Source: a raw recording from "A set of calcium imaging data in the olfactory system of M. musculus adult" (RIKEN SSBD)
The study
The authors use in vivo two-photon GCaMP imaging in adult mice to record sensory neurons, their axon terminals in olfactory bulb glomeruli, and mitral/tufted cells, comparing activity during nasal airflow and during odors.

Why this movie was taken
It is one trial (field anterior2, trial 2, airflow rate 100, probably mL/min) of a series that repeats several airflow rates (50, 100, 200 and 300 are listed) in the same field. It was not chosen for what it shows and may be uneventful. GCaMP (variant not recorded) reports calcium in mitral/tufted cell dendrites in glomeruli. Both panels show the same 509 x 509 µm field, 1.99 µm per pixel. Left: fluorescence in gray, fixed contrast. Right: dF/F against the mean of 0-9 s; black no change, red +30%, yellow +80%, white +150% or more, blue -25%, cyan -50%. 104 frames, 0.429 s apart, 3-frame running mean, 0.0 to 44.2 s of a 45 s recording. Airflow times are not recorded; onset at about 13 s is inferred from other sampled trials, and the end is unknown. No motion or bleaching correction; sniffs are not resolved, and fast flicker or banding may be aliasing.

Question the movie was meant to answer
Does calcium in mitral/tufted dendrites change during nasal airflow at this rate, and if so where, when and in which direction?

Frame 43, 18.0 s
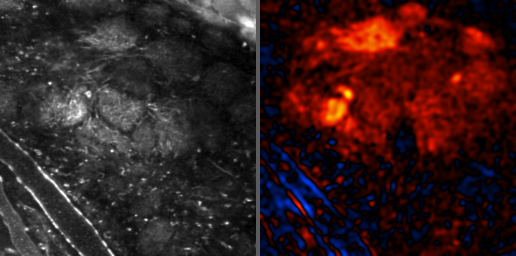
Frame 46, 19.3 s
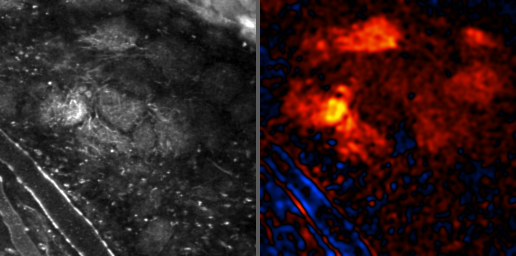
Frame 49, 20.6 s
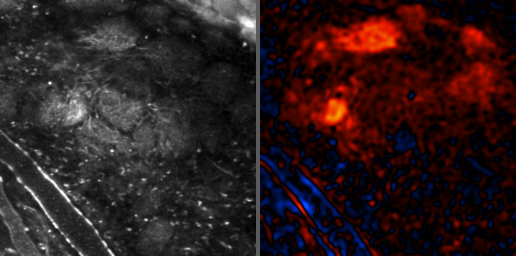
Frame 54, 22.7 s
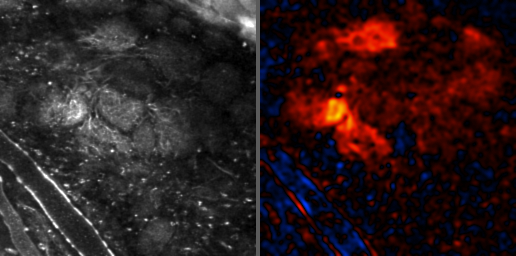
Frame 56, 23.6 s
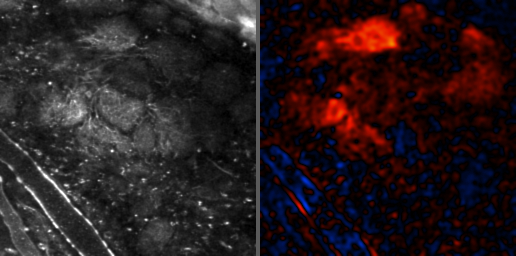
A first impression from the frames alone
Small glomerulus is nearly unmoved by the first drive, then sits below baseline while all its neighbours are active. Its tufts gain only about 7% at 13.7 s between neighbours at 60-100%, reach about 30% by 14.6 s, then stay about 3-6% below baseline from 18.0 s to about 26 s. The loss fills a stable outline with a sharp border. It recovers after the response ends, so bleaching does not explain it, and my notes record that it recurs in other trials at this rate. Local periglomerular or short-axon inhibition, or withdrawal of resting sensory input, could produce it. The depth is no greater than resting excursions; only the duration and repeatability are unusual.

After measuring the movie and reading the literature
One small glomerulus dips while neighbours stay active
When air is blown through a mouse's nose, one small cluster of nerve endings in the smell centre responds late and weakly, then stays at its lowest resting level for about nine seconds, usually without its normal flicker, even while clusters around it remain active.

The cause is undecided: axon-terminal imaging, receptor block and airflow times are missing, and a small focus shift could not be excluded. What is seen is a repeatable dip in one glomerulus.

Its resting flicker is shared across a compact patch matching a round structure below and right of the large central glomerulus. I used that resting outline as the mask; a plain ellipse agrees.

Airflow first excites it, 0.5-0.8 s after its neighbours, to 44-54% at rates 50 and 100, against about 180-215% in the two flanking neighbours. 'Nearly unmoved' therefore describes only the first moments.

It then stays below its resting mean from about 17-18 s to 27-30 s, by 5.3-6.9% in four rate-100 trials and 7.8% in one rate-50 trial. In 5 of 5 trials no resting window of matched length goes as low. Drift, bleaching and scattered light do not explain it, and local registration leaves it unchanged. Single resting frames reach the same depth, so the signal is held at its resting trough. Shared flicker falls below every resting window in 4 of 5 trials; in 100_3 it does not. I infer that spontaneous events pause.

One result warns of an artefact: texture within the glomerulus is weaker in the dip than in resting troughs, which themselves lose texture. Nearby puncta keep most contrast but correlate slightly less.

Are the active neighbours responsible? At rate 50 the dip is as deep although the flanking neighbours have returned near baseline; in the one rate-300 trial, with these neighbours at 86-113%, the glomerulus is excited instead. This speaks against inhibition graded with current neighbour activity, though inhibition begun at onset remains possible. A pause after its own burst fits best, but it is no general rule: other regions show both a low mean and lost flicker in only 3 of 47 cases. A dim patch at lower right is lowered in 6 of 6 movies, including rate 300, after little excitation, which favours suppression sustained by airflow. These two patches are the only ones outside the vessel zone lowered in all five rate-50 and rate-100 trials.

The record has no paper text, and the likely source, Iwata and colleagues 2017, is known only by citation. Sparse suppression and biphasic responses to odors in mitral/tufted glomeruli are known, often with reduced glutamate. What may remain new is a seconds-long hold at the resting trough after airflow, in one glomerulus of one field.

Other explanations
1. Suppression sustained by the airflow, including withdrawal of resting input: about 30%. For: recovery begins after neighbours switch off at about 24 s; a second dim patch at lower right is below all its resting windows from about 16 s in 6 of 6 movies, including rate 300. Against: at rate 300 the small glomerulus is excited in the same period (1 trial); airflow times are unrecorded. An effect of dose would still fit.

2. Lateral inhibition from neighbours: about 15%. For: late weak onset beside strong neighbours; at rate 50 it is -2.5% at 13.7 s while the right neighbour is +97%. Against: the dip is as deep when flanking neighbours are near baseline (rate 50) and absent when they are at +86 to +113% (rate 300).

3. Small axial shift or other imaging artefact: about 10%. For: texture in the dip is weaker than in resting troughs, with pattern correlation 0.88-0.90 against 0.95-0.97; nearby puncta also correlate less in the dip (0.91-0.96) than late (0.96-0.98). Against: puncta keep 0.87-1.06 of their contrast; resting troughs lose texture too; the loss ends at one glomerulus's outline; flicker vanishes in 4 of 5; neighbour scatter would push upward.

4. Chance resting trough: under 2% (0 of 35 windows in each of five trials).

The remainder is unassigned.

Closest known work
Nearest: PMC8059884 (opened at passages), glutamate and calcium imaging of mitral/tufted glomeruli. Same: suppression below baseline and biphasic excitation-suppression exist (glutamate: 7.2% pure, 3.5% biphasic of glomerulus-odor pairs), and suppressed calcium usually accompanies reduced glutamate. Differs: odors, not airflow. Left as possibly new: a seconds-long hold at the resting trough after nasal airflow, mostly with loss of flicker, in one glomerulus.

PMC11908152 (opened at passages): awake mitral/tufted glomeruli; stronger odor drives more suppression in subsets. Differs: odor; here the lowest rate gives the dip and the highest does not.

PMC13116878 (opened at passages): stable glomerulus-specific basal activity, partly airflow-driven, with ongoing fluctuations, lowered by TTX. Supports a floor below rest; does not show this sequence in the passages read.

PMC3166066 (opened at passages): resting mitral/tufted firing in rat is not mainly driven by receptor neurons; weakens input withdrawal as sole cause.

PMC5179112 (search abstract only): excitation followed by inhibition within a breath, without odor.

PMC4463813 (search opening only): afterhyperpolarization in mitral cells, a possible mechanism.

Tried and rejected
Lateral motion: registration, simulated shifts, local registration, rejected. Axial shift: texture test, not excluded. Bleaching, rejected. Chance trough, rejected. Mask choice: ellipse, same result. Neighbour activity as graded cause of the late dip, not supported. Flicker loss in all five trials: came out 4 of 5. General post-burst quiet: 3 of 47 cases, rejected as a field-wide rule. Uniqueness in the field: two patches, not one.

Processing: the three-frame running mean stretches edges and makes neighbouring frames dependent, but cannot make a nine-second dip or selectively remove flicker. Fixed display contrast, gamma (inverted here) and the unsubtracted offset alter size, not sign. Light smoothing cannot make a loss between brightening neighbours. The resting windows overlap and are not independent.

A check stopped on a script error; its finished trials are used and the rest was rerun in a check. One rate-50 and one rate-300 trial were opened; rate 200 was not, the movie limit being reached.

